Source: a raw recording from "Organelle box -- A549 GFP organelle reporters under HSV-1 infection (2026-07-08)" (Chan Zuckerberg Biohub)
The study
Live A549 human lung adenocarcinoma cells, each well carrying one GFP organelle marker, are left uninfected or infected with mCherry-tagged herpes simplex virus 1 (HSV-1) at MOI 3 and imaged every 3 h on a spinning-disk confocal.

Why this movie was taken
It is one of 18 uninfected control fields (wells A3, D3) for this marker, for comparison with 32 infected fields (wells B3, C3). It was not chosen for what it shows. Top left: GFP-tagged TOMM70 (mitochondrial outer membrane), a maximum projection that may not span the cells' whole depth. Top right: label-free phase reconstructed from brightfield, one plane. Bottom left: virus mCherry channel, one plane; no virus was added here. Bottom right: Hoechst (DNA), one plane. Seven frames, 0 to 18 h after virus was added to the infected wells; 0.351 µm per pixel. Cells can move, divide or detach unseen between frames. Fluorescence is reduced in size, at fixed contrast with gamma 0.7, so the brightest parts can saturate. Bleaching, drift and focus are uncorrected. Fields of one well may overlap and are not independent replicates.

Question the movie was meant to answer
Without virus, what do the mitochondria, cell shapes, nuclei and cell numbers do over 18 h, if anything, as a baseline for the infected wells?

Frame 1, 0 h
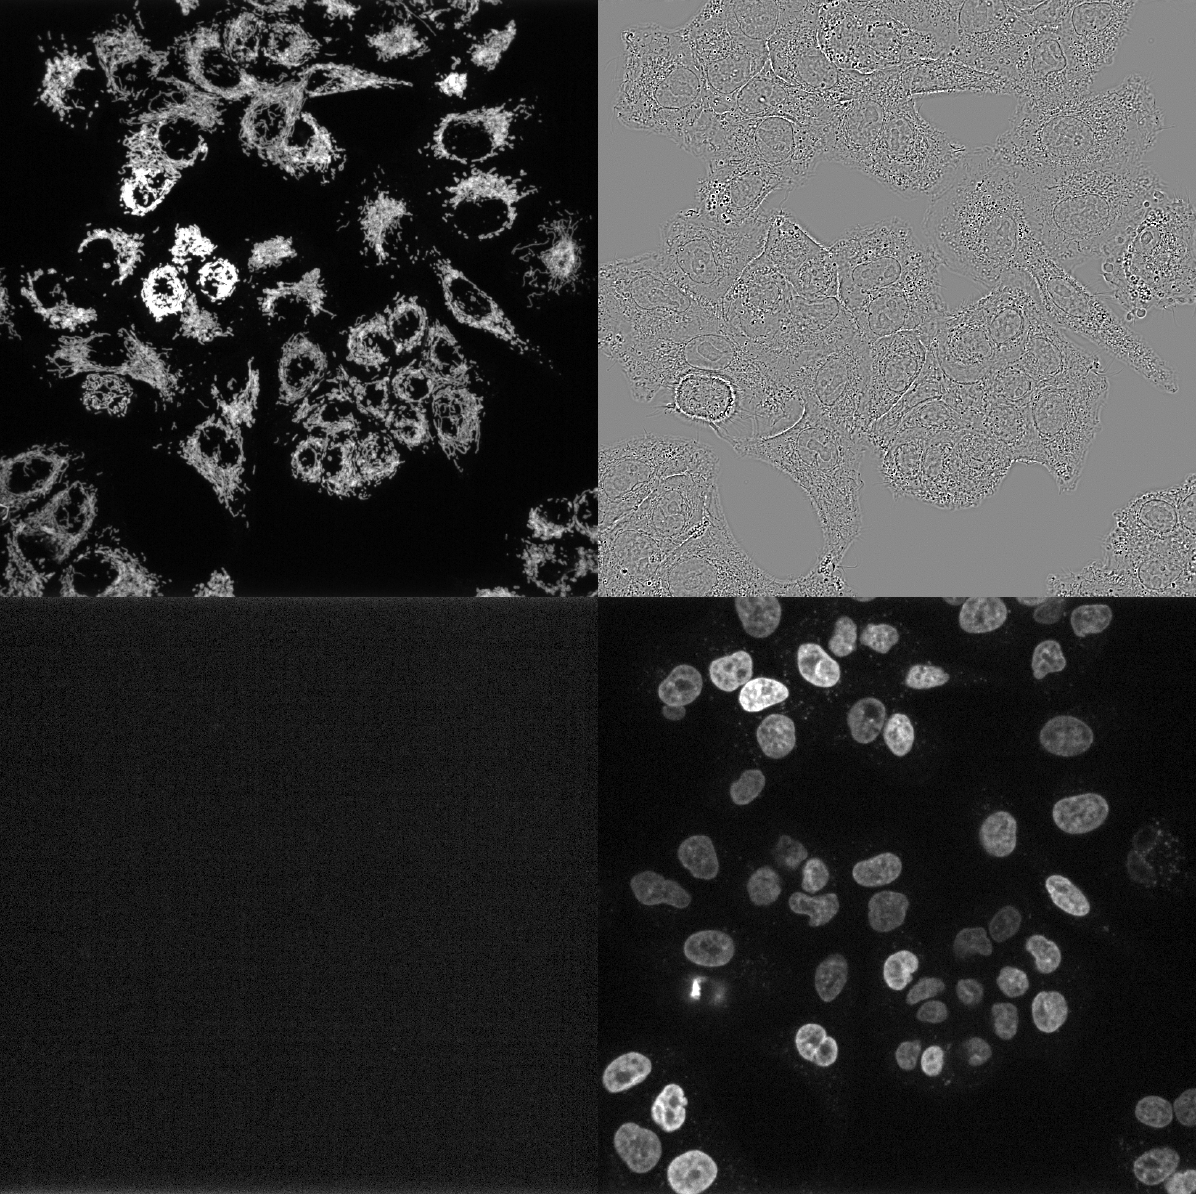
These are A549 cells, a lung adenocarcinoma line that spreads, crawls and divides on the dish, growing as epithelial islands with bare gaps between them. TOMM70, an outer-membrane receptor that helps bring proteins into mitochondria, carries the GFP and so outlines each cell's mitochondria, a network continually remodelled by fusion, fission and transport along microtubules. HSV-1 is known to remodel mitochondria as infection progresses (PMC11045090) and to disturb nuclei and cell shape; this uninfected well tests how much those features change without it.

At the start most cells look healthy and well spread. Their mitochondria are a mix of threads and short rods, densest around the nucleus, often as a crescent on one side, and sparser toward the edge. Most nuclei are smooth ovals with Hoechst-dark areas that are probably nucleoli. A tight group of small cells sits within the central island. A few cells have much brighter TOMM70, probably from higher reporter expression, though compact shape may add to it.

The population is cycling: one rounded cell has condensed DNA and mitochondria dispersed through its cytoplasm, so it is in mitosis, possibly anaphase if the fainter patch beside the bright DNA is a second chromosome set. One blebbing, vesicle-filled cell at the margin has two very faint nuclei side by side, with its mitochondria massed next to them; it is probably binucleate and may be stressed. The mCherry channel shows no signal above background, as expected.

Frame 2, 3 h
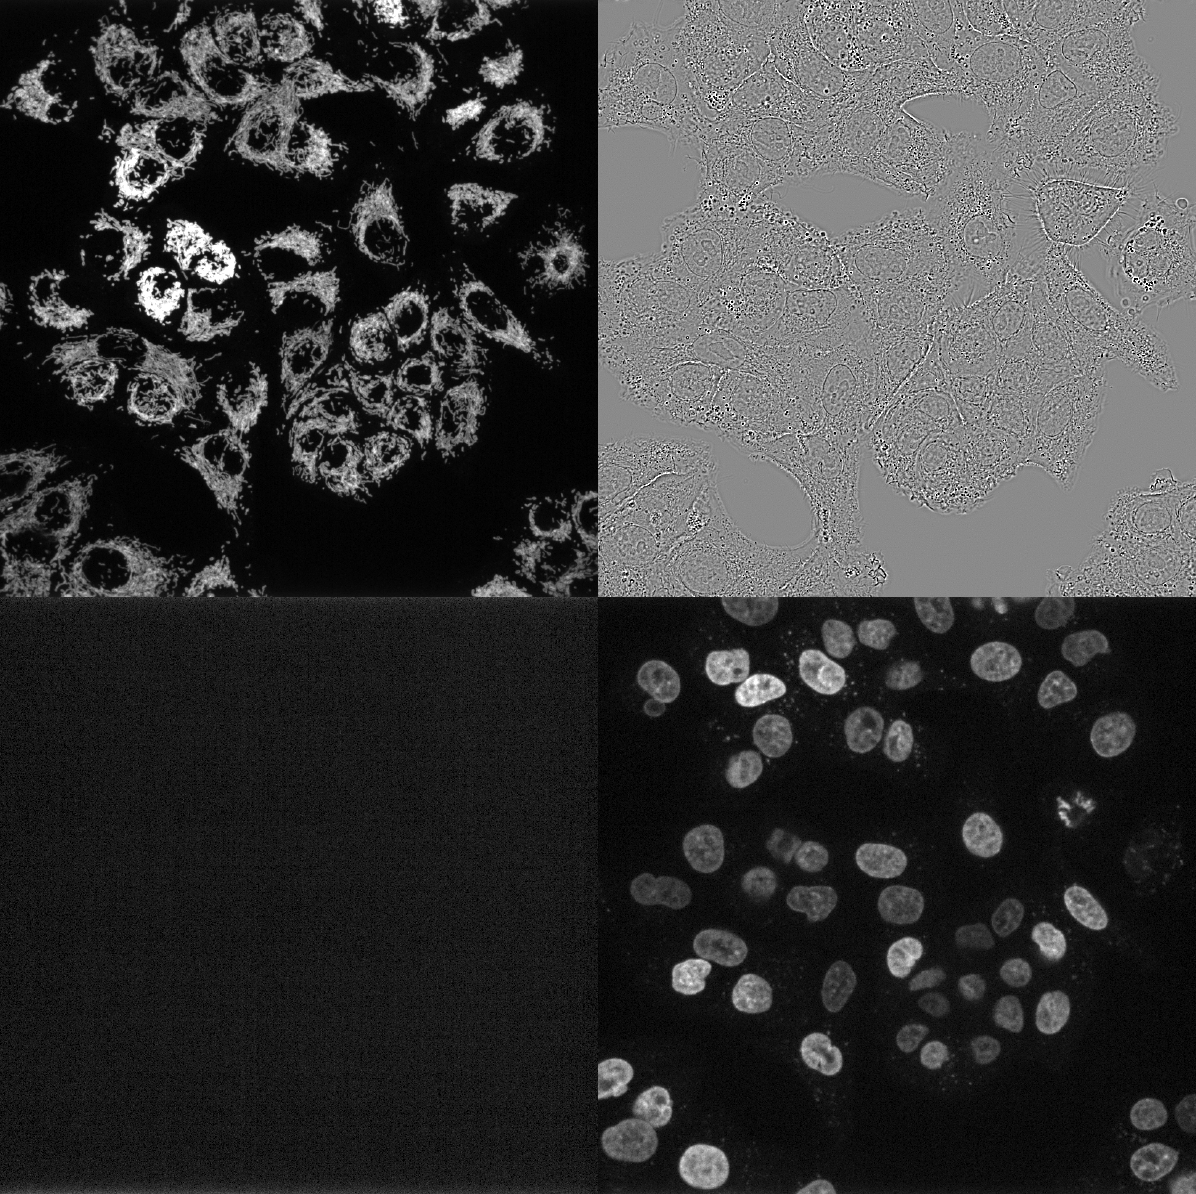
The population keeps cycling, and the mitotic cell from 0 h has apparently finished dividing: two similar-sized nuclei with decondensed chromatin now lie side by side where it was. Mitochondria went to both presumed daughters and form networks around each nucleus, so each inherited a share without needing to build a new one. Completion within 3 h fits a normal mitosis but does not settle whether the 0 h cell was in anaphase.

A second cell, spread with an oval nucleus at 0 h, has entered mitosis. Its chromosomes are condensed into irregular arms, probably prometaphase, and its edge has drawn in, leaving fine retraction fibres that tether it to the dish as it rounds.

Elsewhere, cell edges have advanced and narrowed the gaps, cutting bare area from about 23% to 18% of the field, while most mitochondria remain threads and short rods. The marginal cell persists. Its mitochondria now ring a round, Hoechst-free body beside its faint nuclei, perhaps a vacuole or inclusion that displaces them. mCherry stays at background, so these changes are baseline behaviour.

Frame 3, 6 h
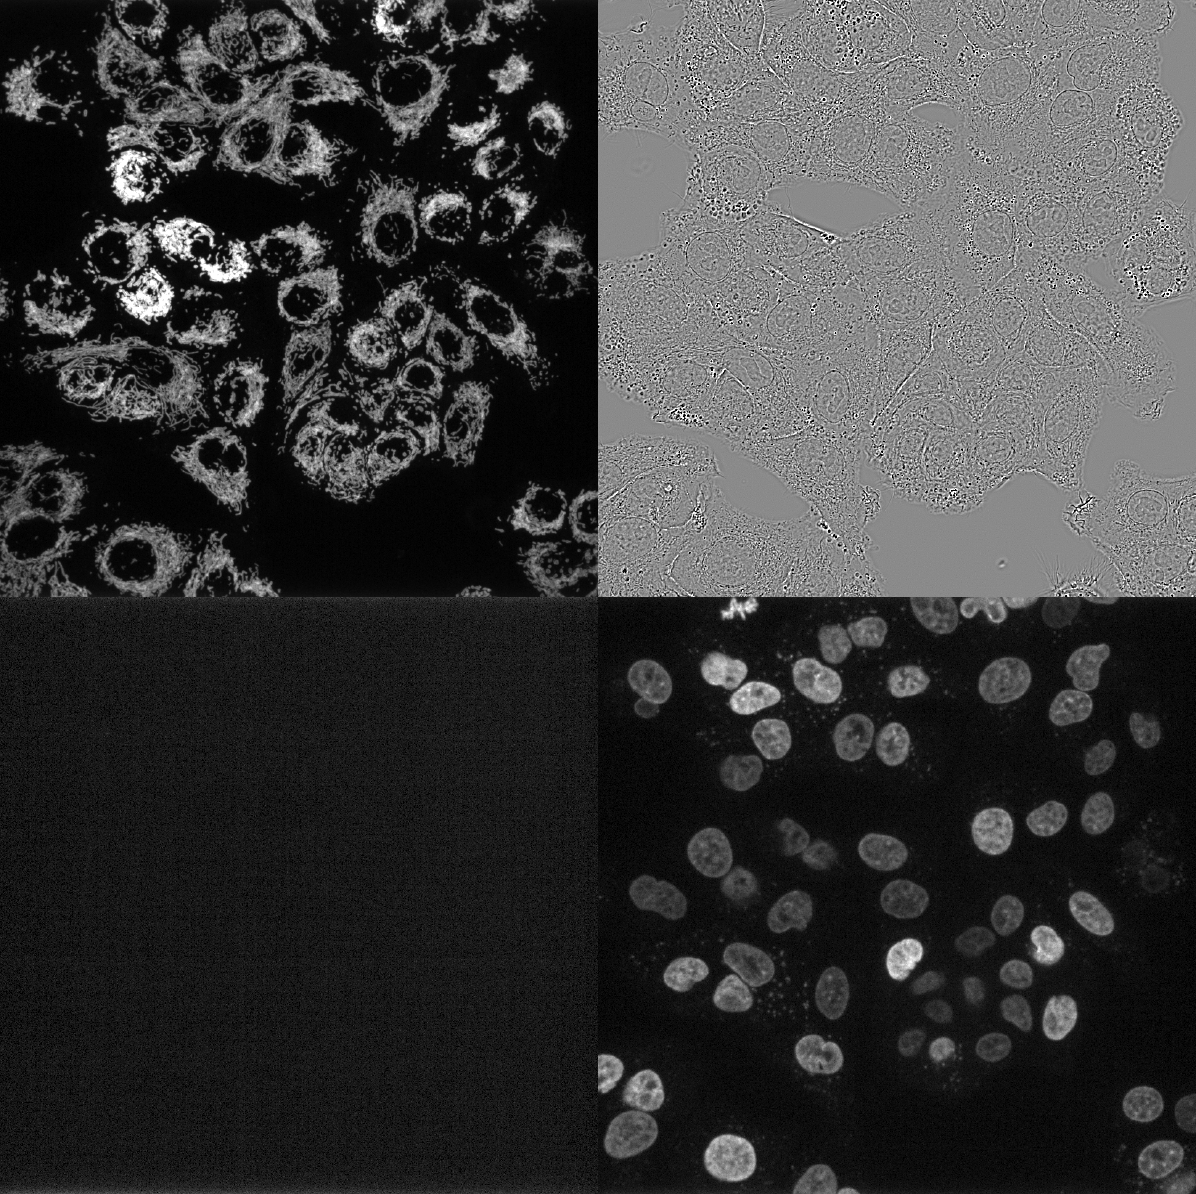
The population keeps dividing. The prometaphase cell from 3 h has probably completed mitosis: two similar oval nuclei with decondensed chromatin occupy its place, each with a share of mitochondria as short rods and threads, and the daughters have respread. Beyond it, toward the same side of the field as the vesicle-filled cell, two smaller nuclei, each with its own mitochondria, now lie where one large nucleus was, probably a whole division between frames. A cell at the top edge has newly condensed chromosomes, so it has entered mitosis. Another at the bottom edge has drawn in, leaving retraction fibres; it is probably rounding for mitosis, though its DNA is out of view.

Cell edges have advanced again, nearly closing one gap in the island and narrowing others, so bare area is down to about 13% of the field. Spreading and migration do this, with division adding cells. Most interphase mitochondria keep their threads and rods, with no population-wide fragmentation or collapse around nuclei. The marginal cell is still attached but conspicuously vesicle-filled, and its two nuclei stay very faint in Hoechst. mCherry stays at background.

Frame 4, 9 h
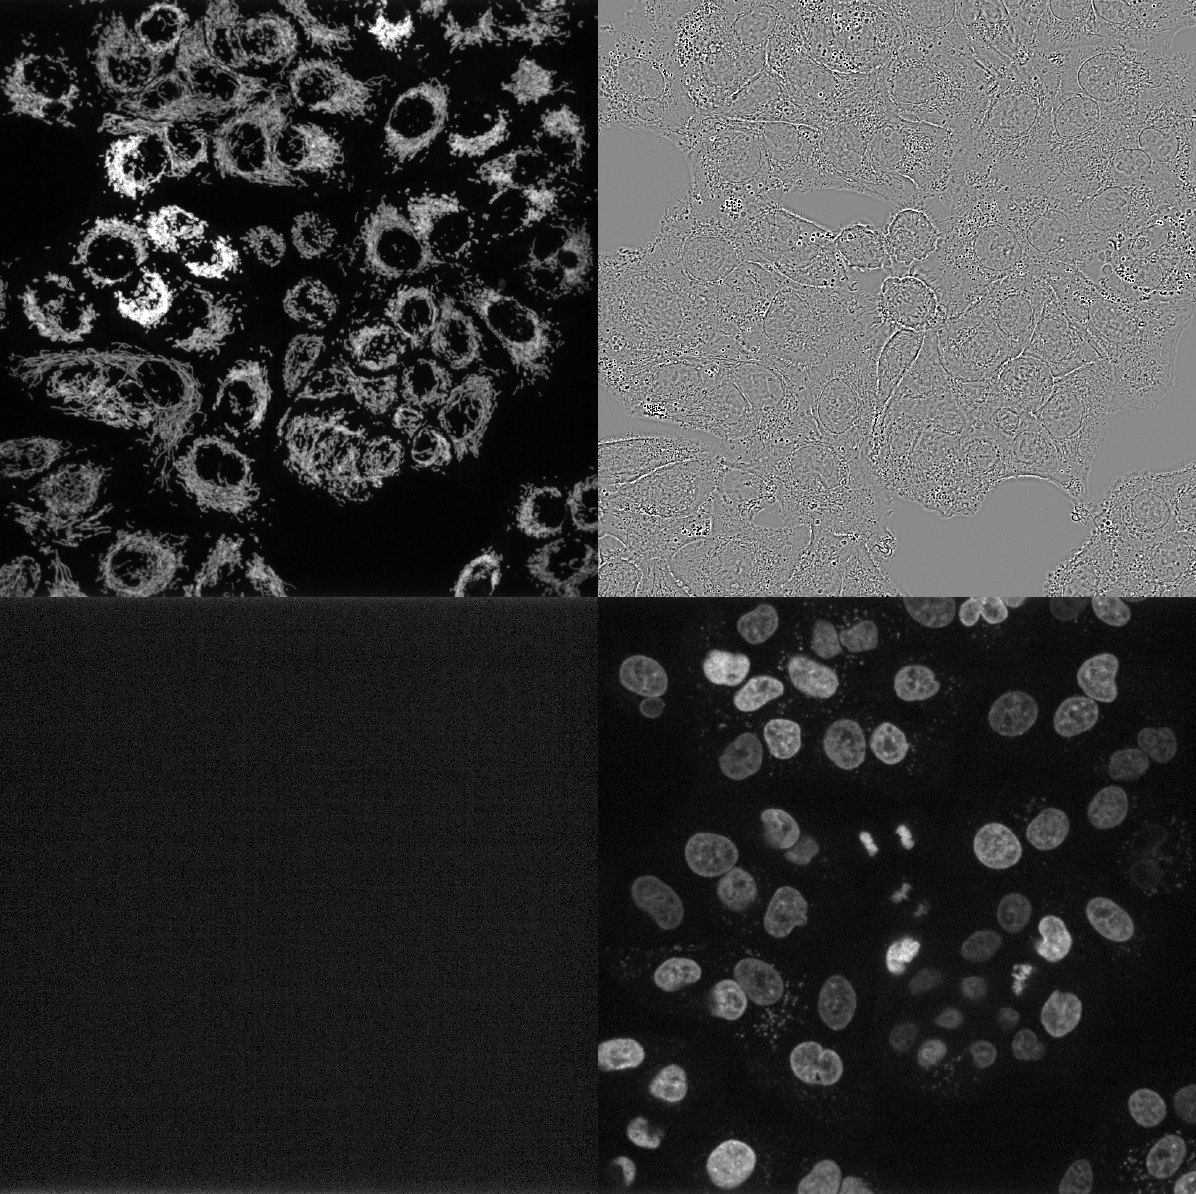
Division is especially active now, with three cells in the central region in mitosis at once. One that was spread with an oval nucleus at 6 h has split its chromosomes into two compact sets, each in its own rounded cell body, so it is in late anaphase or telophase with cytokinesis well advanced. Just below it, a neighbour is still one rounded body but holds two separate condensed DNA masses, so it is probably in anaphase. A small cell within the tight group also has condensed DNA, its stage unclear in one plane. In the two rounded cases mitochondria are short rods spread through the cytoplasm, already shared between the daughters in the first. In other cells cyclin B1/CDK1 phosphorylates DRP1 in mitosis, keeping mitochondria as short rods that distribute to both daughters (PMC11977278).

At least two more cells have probably divided wholly between frames: a large nucleus at the lower-left corner has given two small, unevenly stained ones, and one in the tight group has given two small nuclei, each ringed by mitochondria. The two edge cells noted at 6 h have probably left mitosis: an interphase nucleus with surrounding mitochondria lies near each position, though second daughters cannot be confirmed.

Cell edges continue to close gaps, to about 9% bare area. The vesicle-filled marginal cell remains attached, its two faint nuclei smoothly outlined, which argues against imminent death. Interphase mitochondria keep their mixed form, and mCherry stays at background.

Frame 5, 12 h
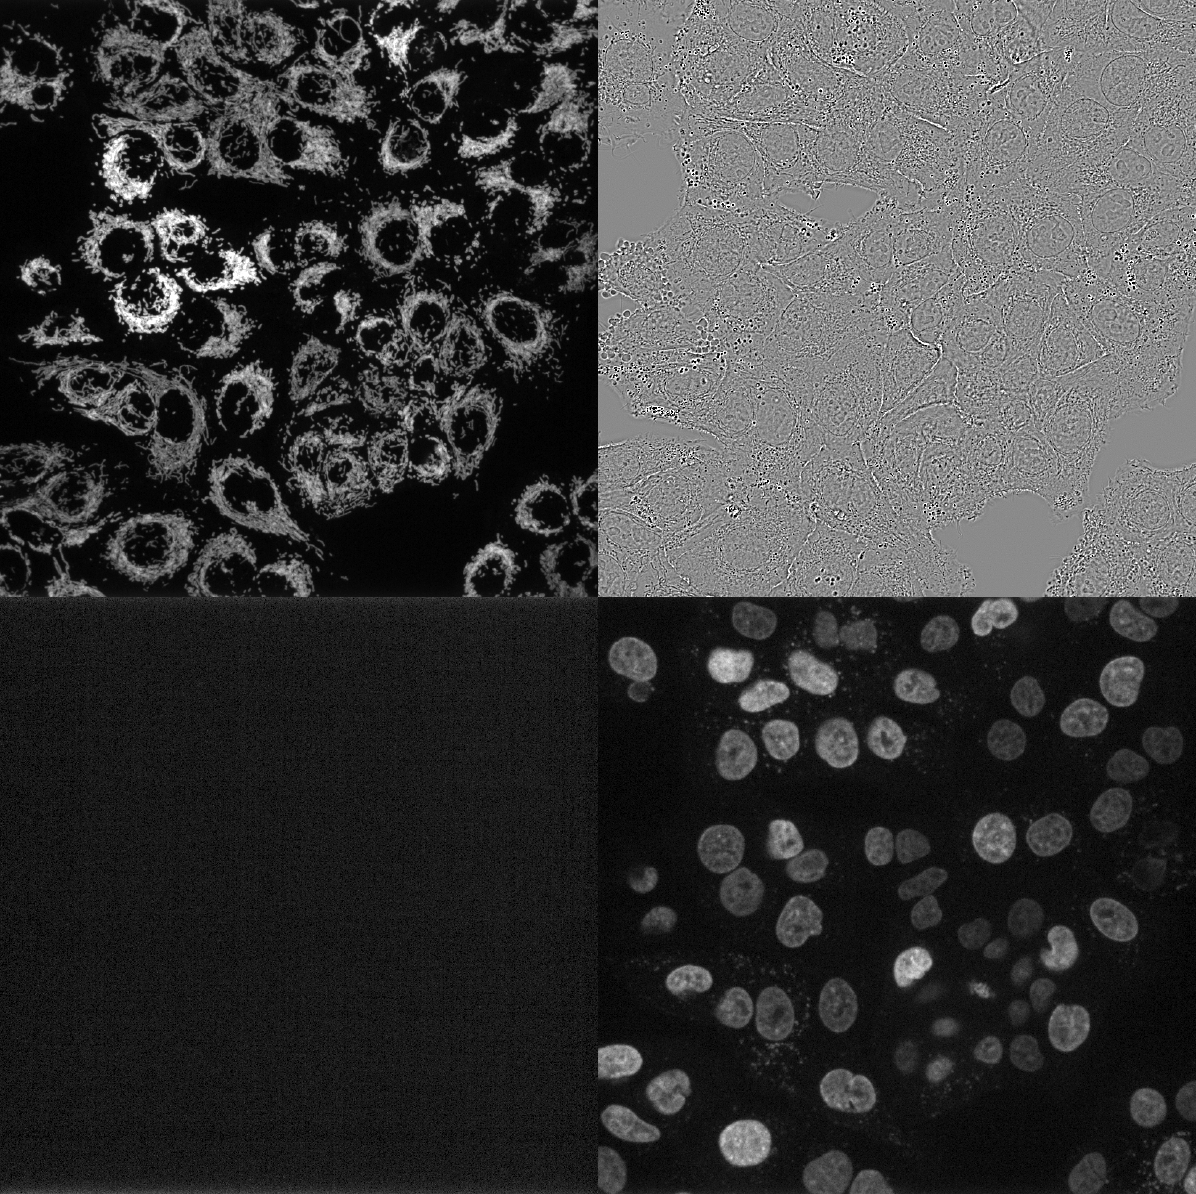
The mitoses of 9 h have run to completion. The telophase pair is now two interphase-like nuclei, and the rounded neighbour below it has also left two nuclei. The small dividing cell in the tight group has probably left a pair too. Daughters have flattened back into the sheet; their mitochondria, mostly short rods, have moved from even dispersal into clusters and crescents beside each nucleus. This probably reflects microtubule-based transport as the interphase array re-forms.

Other cells probably divided entirely between frames. In the upper island one large nucleus has become two smaller ones, each already ringed by its own mitochondria, and another small nucleus in the tight group has been replaced by a pair. At the left margin, two small nuclei, each near a separate mitochondrial mass, replace one larger nucleus. Both of these daughters sit among bubble-like vesicles or blebs, so incomplete respreading or stress is possible. In the tight group, another small cell has bright, irregular DNA, probably newly mitotic.

Spreading cells and added daughters have narrowed the gaps to about 6% of the field. Most other cells keep threads and rods, the vesicle-filled cell at the opposite margin persists, and mCherry stays at background.

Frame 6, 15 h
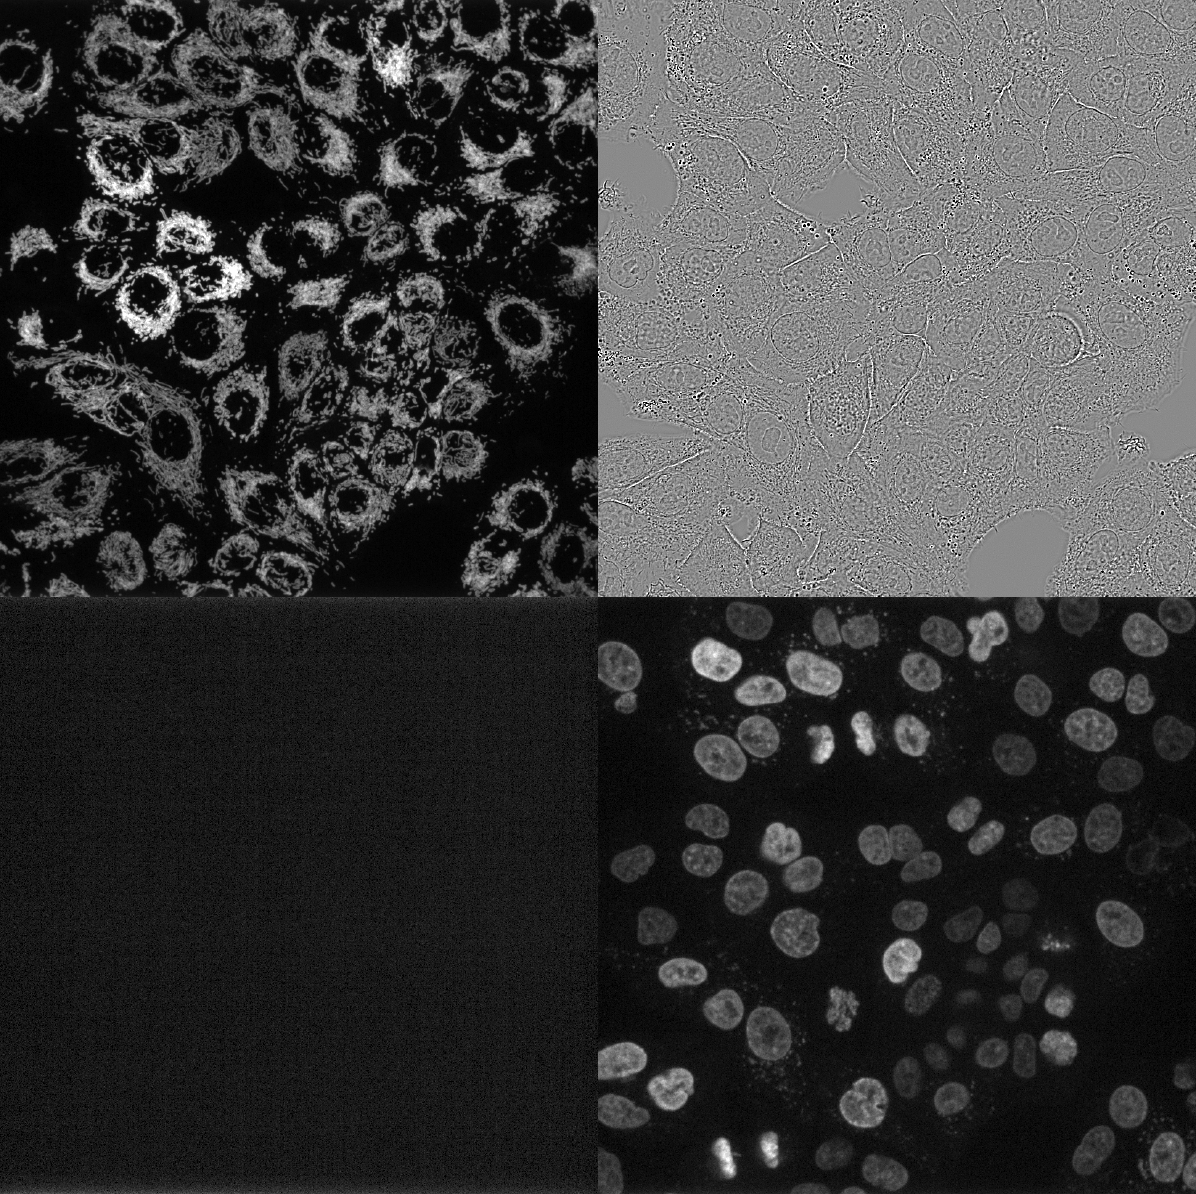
Division is still brisk, so this uninfected population is nowhere near arrest. Two cells that had single interphase nuclei at 12 h, one in the upper island and one at the bottom edge, now each hold two parallel bars of compact chromatin in late anaphase or telophase. Their mitochondria are already shared between two bodies of similar size. A spread central cell has drawn in and condensed its chromosomes, probably in prometaphase; another, beside the tight group, has rounded around compact, irregular DNA.

At least four other cells probably divided wholly between frames. In one with fairly bright TOMM70, the two daughters each carry about half the parent's total signal while their mitochondria stay as bright as the parent's, as expected if existing reporter-bearing mitochondria were partitioned rather than diluted.

The left-margin daughters have larger nuclei and have lost most of the surrounding bubbles, which favours delayed respreading over stress. Spreading continues to shrink the gaps, to about 4% of the field. Interphase cells keep threads and rods, often as perinuclear rings or crescents, so this asymmetry occurs without virus. mCherry stays at background.

